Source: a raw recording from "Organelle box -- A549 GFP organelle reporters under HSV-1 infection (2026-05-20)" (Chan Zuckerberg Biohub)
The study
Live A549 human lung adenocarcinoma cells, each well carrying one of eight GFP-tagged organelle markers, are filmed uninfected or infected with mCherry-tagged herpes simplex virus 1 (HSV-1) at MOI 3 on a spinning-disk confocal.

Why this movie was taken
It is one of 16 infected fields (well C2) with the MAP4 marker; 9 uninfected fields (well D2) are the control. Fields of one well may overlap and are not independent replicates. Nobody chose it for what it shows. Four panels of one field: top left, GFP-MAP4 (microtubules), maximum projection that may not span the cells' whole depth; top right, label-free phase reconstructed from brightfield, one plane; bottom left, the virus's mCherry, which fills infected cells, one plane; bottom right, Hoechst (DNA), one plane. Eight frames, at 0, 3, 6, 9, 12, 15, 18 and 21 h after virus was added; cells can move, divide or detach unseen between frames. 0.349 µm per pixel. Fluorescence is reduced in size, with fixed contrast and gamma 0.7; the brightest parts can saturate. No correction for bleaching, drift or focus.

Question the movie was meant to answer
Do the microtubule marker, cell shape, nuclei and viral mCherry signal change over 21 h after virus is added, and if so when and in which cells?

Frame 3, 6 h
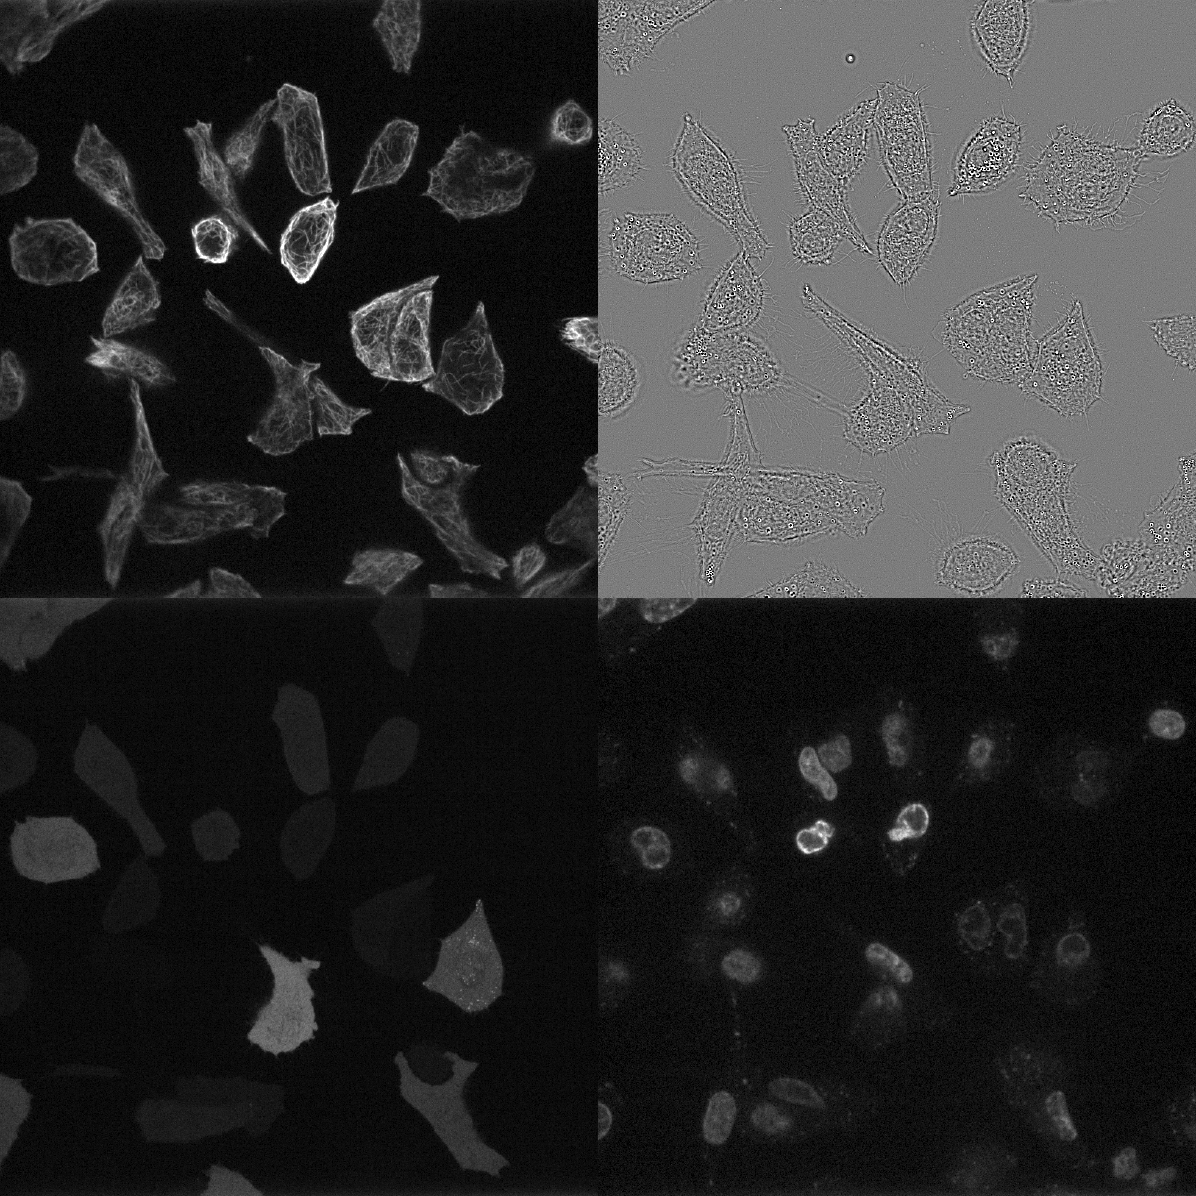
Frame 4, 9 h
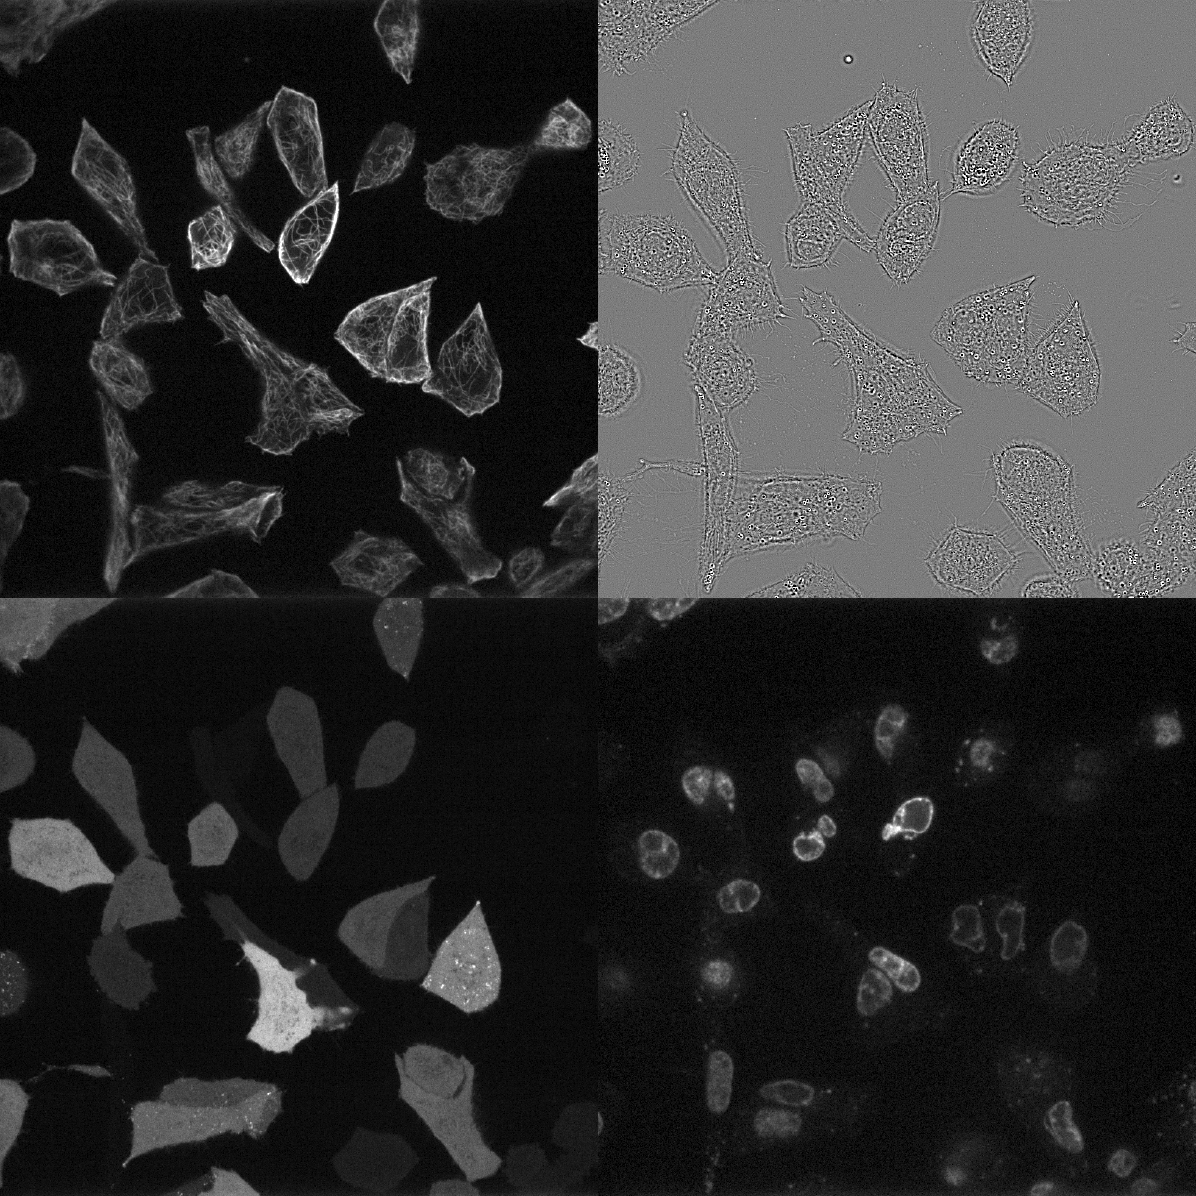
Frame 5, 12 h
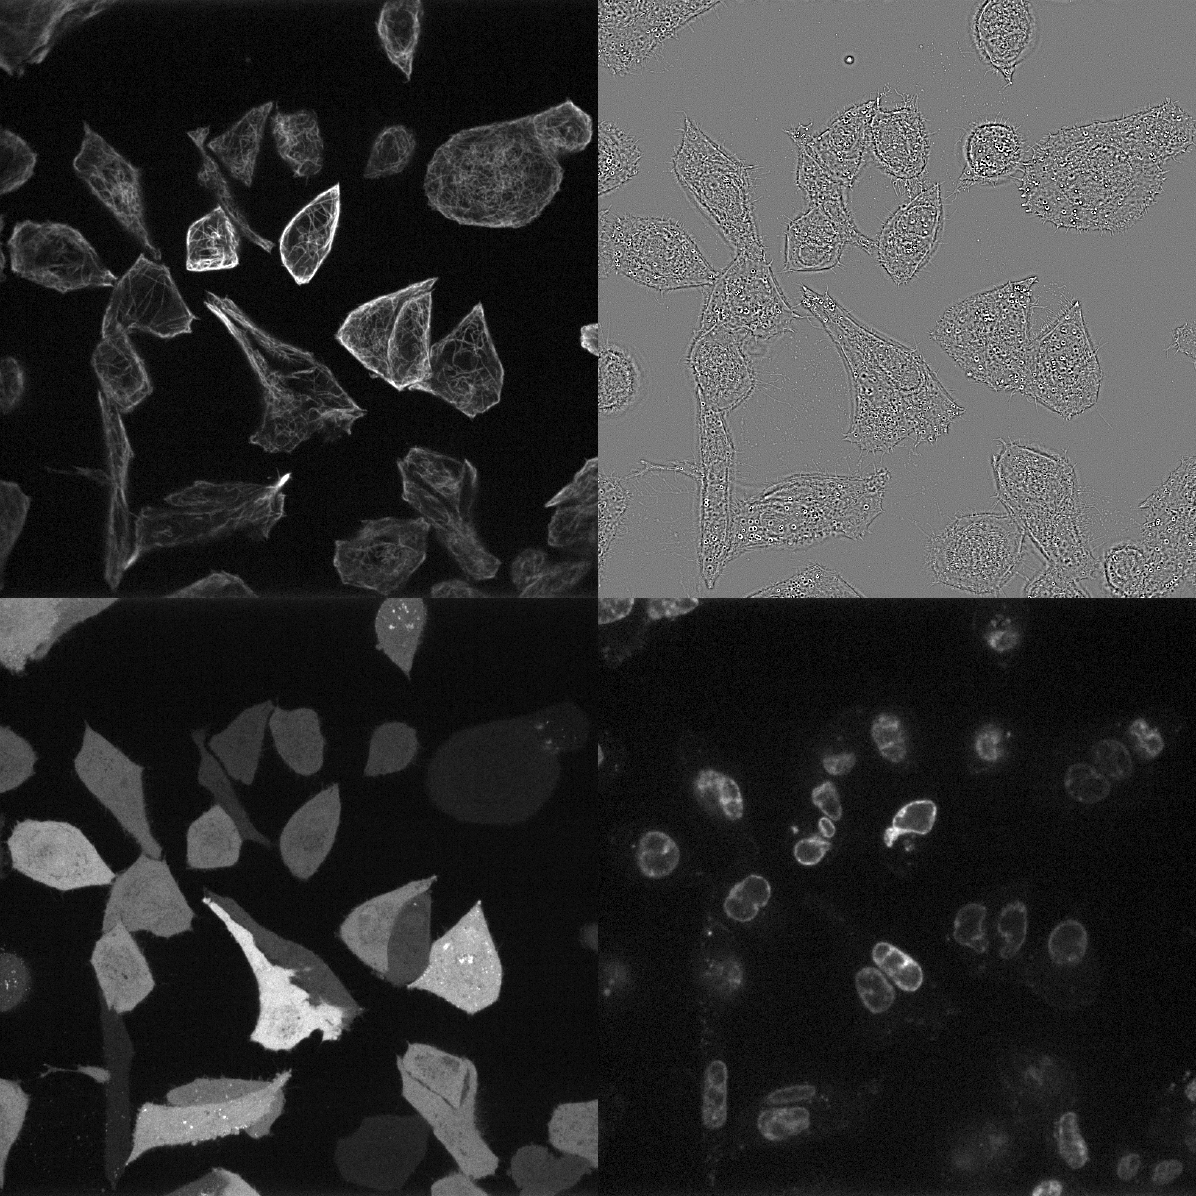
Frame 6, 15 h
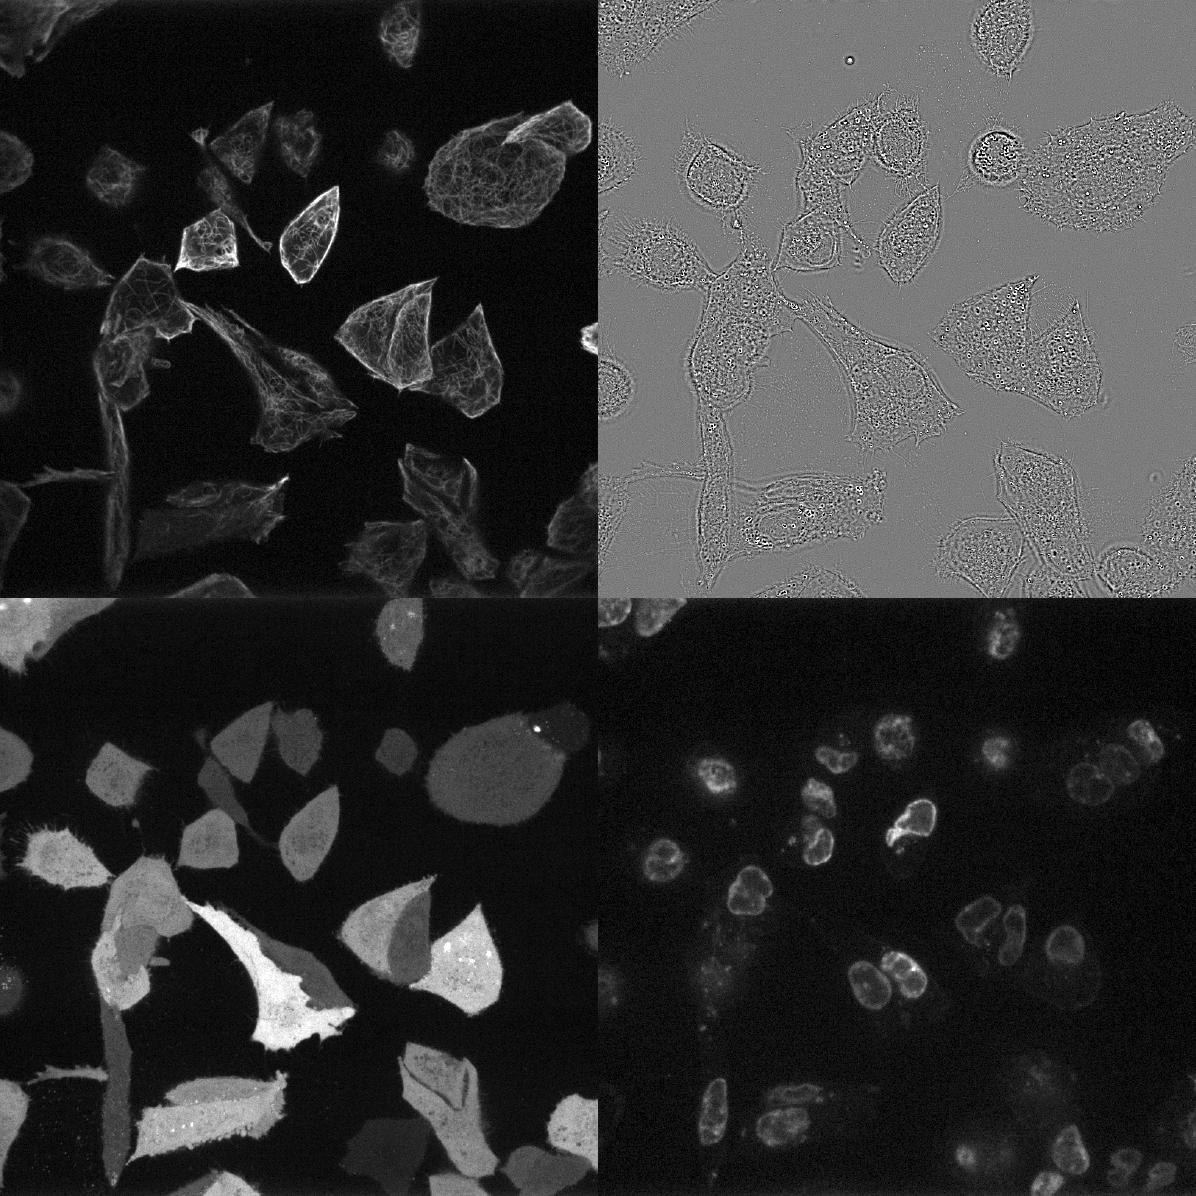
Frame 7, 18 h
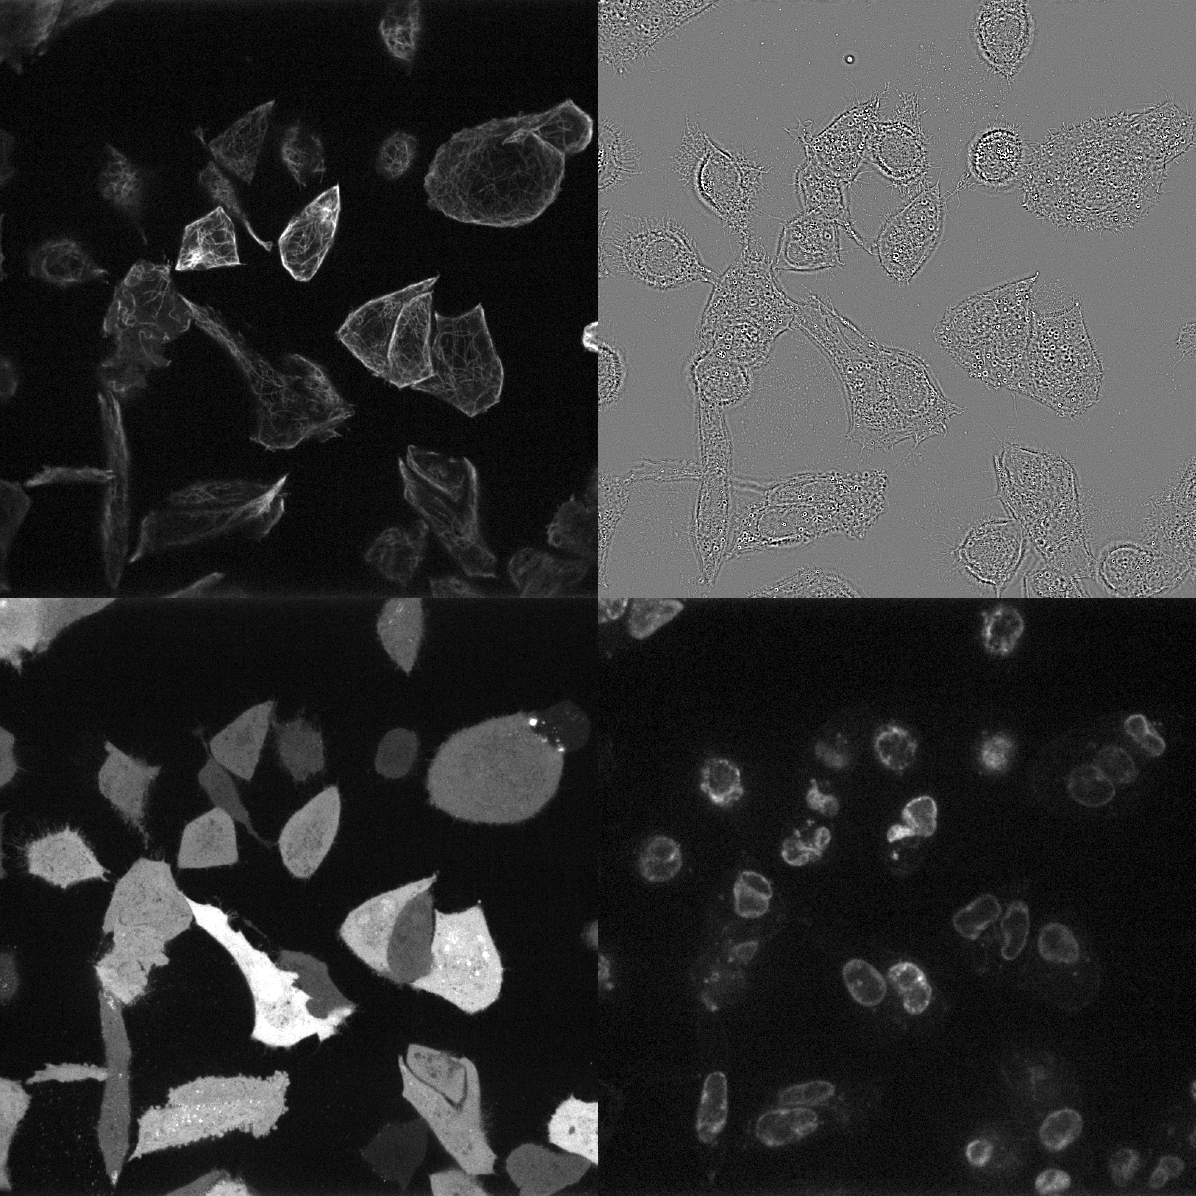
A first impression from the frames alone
Neighbouring nuclei both show chromatin cleared to the rim although their mCherry differs severalfold. Seen: the two adjacent nuclei that probably belong to this pair are both rimmed with cleared interiors from 9 h onward, while one cytoplasm becomes the brightest in the field and the other stays among the dimmest to 21 h. Patches in the late partner's nucleus were visible at 6 h, before its reporter. Established: HSV-1 replication compartments push chromatin outward. Inference: reporter output and nuclear remodelling may be set separately, for example by cell-specific translation or turnover of the mCherry product, or by few genomes replicating in a full-sized compartment. Assigning nuclei to cells where they overlap is uncertain.

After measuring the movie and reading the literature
Similarly cleared nuclei, fivefold different virus reporter signal
Two touching herpes-infected cells both had chromatin pushed aside by 12 hours, yet one glowed about five times brighter with the virus's red reporter; most dim cells in the four fields measured also had cleared nuclei, though neighbours this different were uncommon.

What this claim most needs cannot be done here: labelling replication compartments, counting genomes and measuring cleared volume in depth. Causes below are inference.

Two touching infected cells both have displaced chromatin and differ severalfold in viral mCherry. From 9 h the Hoechst-dim nucleus lies in the bright cell and the Hoechst-bright nucleus in the dim partner. Nuclear mCherry is 195 against 34 at 12 h and 226 against 43 at 15 h; later ratios are lower bounds because the bright cell saturates. Cleared fractions are 0.55 and 0.50 at 12 h, but 0.50 and 0.29 at 9 h.

The nuclei are not alike. The bright cell has one merged clearing with a thin rim; the partner has separate holes with dense chromatin between them, and a rim-to-centre ratio within the control range. The partner is mid-ranked in brightness at 12 h and in the lower third later. Its patchy nucleus at 6 h, with no appreciable red in its exposed cytoplasm, overlaps the bright neighbour and is only borderline by measurement.

In four fields of one well, most of the dimmest quartile is cleared: 81% of 21 nuclei at 15 h, against 95% of 21 in the brightest. Clear fraction correlates with mCherry to 12 h and not detectably after. Against a clean separation, rim-to-centre ratio remains weakly correlated to 21 h (rho 0.22-0.32). Neighbours as different as the focal pair are uncommon: in the other three fields 2 of 12, 0 of 10 and 1 of 10 close cleared pairs differ at least threefold at 12, 15 and 18 h. Both uninfected fields lack red and population clearing.

The ordinary reading is that clearing is early and levels off while reporter is graded, through onset, genome number or host capacity. The partner's plateau argues against delay alone; its less merged nucleus argues for some delay. Translation or mCherry turnover is neither needed nor excluded.

Hoechst and mCherry are single planes, so projection did not create the pair, but one plane can hide or exaggerate holes, and a noisy measure that levels off could erase a late correlation.

No paper accompanies the record. The nearest, PMC5161387, shows mCherry level is variable, persistent and correlated with genome number; PMC5671993 covers onset and compartment area, PMC6832731 the merging of compartments and marginalisation. Only the paired live read-out to 21 h in A549 is left as new, and it is expected. Clearing before reporter rests on 10 of 41 nuclei at 6 h, is not significant against 3 h infected nuclei (p 0.055), and one of three tracked cases lost its clearing.

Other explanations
1. The partner is simply behind: about 35% as a contributor. For: red onset one frame later, separate holes, lower rim ratio. Against: red stops rising at 15 h at one fifth of its neighbour. The plateau is uncorrected for bleaching or focus and the cell retracts. 2. Fewer genomes or lower expression capacity (included in the best explanation): fits a persistent low level; the several holes do not obviously favour fewer genomes, and counts in one plane after merging mean little. Untested. 3. Reporter and nuclear programme set separately, by translation or mCherry turnover (the reader's idea): about 10%; no test here, and the persisting rim/centre correlation is against complete separation. 4. Both nuclei in the bright cell: under 3%, from mCherry, phase and GFP outlines. 5. Imaging artefact for the pair: under 5%. Saturation understates the 18-21 h difference; nuclear edges are sharp in both (0.82-0.92 from 12 h) and red is unrelated to sharpness (|rho| 0.15 or less). mCherry and Hoechst are single planes, not projections, so summing of overlapping cells is limited, but one plane may miss or exaggerate holes. 6. Metric noise: about 7% of red-negative controls pass the threshold (23 of 325), and some dim 'cleared' objects are debris or defocus.

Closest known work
Nearest: PMC5161387 (Cohen & Kobiler 2016; opened, passages): CMV-driven mCherry HSV-1; mCherry varies between cells, relative level is largely kept through infection and correlates with number of replicating genomes (r 0.50-0.57) and late expression. Same: graded, persistent reporter spread. Differs: no chromatin read-out; Vero, HFF, HeLa. PMC5671993 (Ralph 2017; opened, passages): onset varies by over 3 h; total replication-compartment area varies between cells at 4 h by FISH. Differs: fixed cells, not paired with mCherry to 21 h. PMC6832731 (Aho 2019; opened, passages): compartments enlarge and coalesce while chromatin is marginalised and smoothed. Differs: no comparison with a free reporter. PMC6570482 (Drayman 2019; opened, passages): ICP4 varies about 100-fold; compartment stage linked to ICP4 level. PMC10901367 (opened, passages): early and late reporter times weakly correlated per cell (R2 about 0.22). PMC7948757 (opened, passages): single-cell staging. PMC5378911, PMC13757682, PMC6546242: abstracts only, not opened. Left as new: only the paired read-out of chromatin clearing and free mCherry in the same live A549 cells to 21 h, an expected combination.

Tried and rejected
Both nuclei in one cell: rejected by overlays. First two-seed watershed merged the nuclei at 9 h and failed; redone with line seeds. A check per-nucleus values at 15-18 h merged both nuclei and are not used. Rim/centre alone misses multi-hole nuclei, so clear fraction was added; it finds the visible infected-control difference (0.32 against 0.02 at 12 h). The two measures disagree on late correlation with mCherry, and both are reported. Gallery: several dim nuclei are truly hollow (other4 red 4, other3 red 9), but others such as other4 red 1 are debris or defocus, so the 15-fold spread in other3 and the dim tail may be inflated. Strict independence of clearing and mCherry: rejected, they correlate to 12 h.

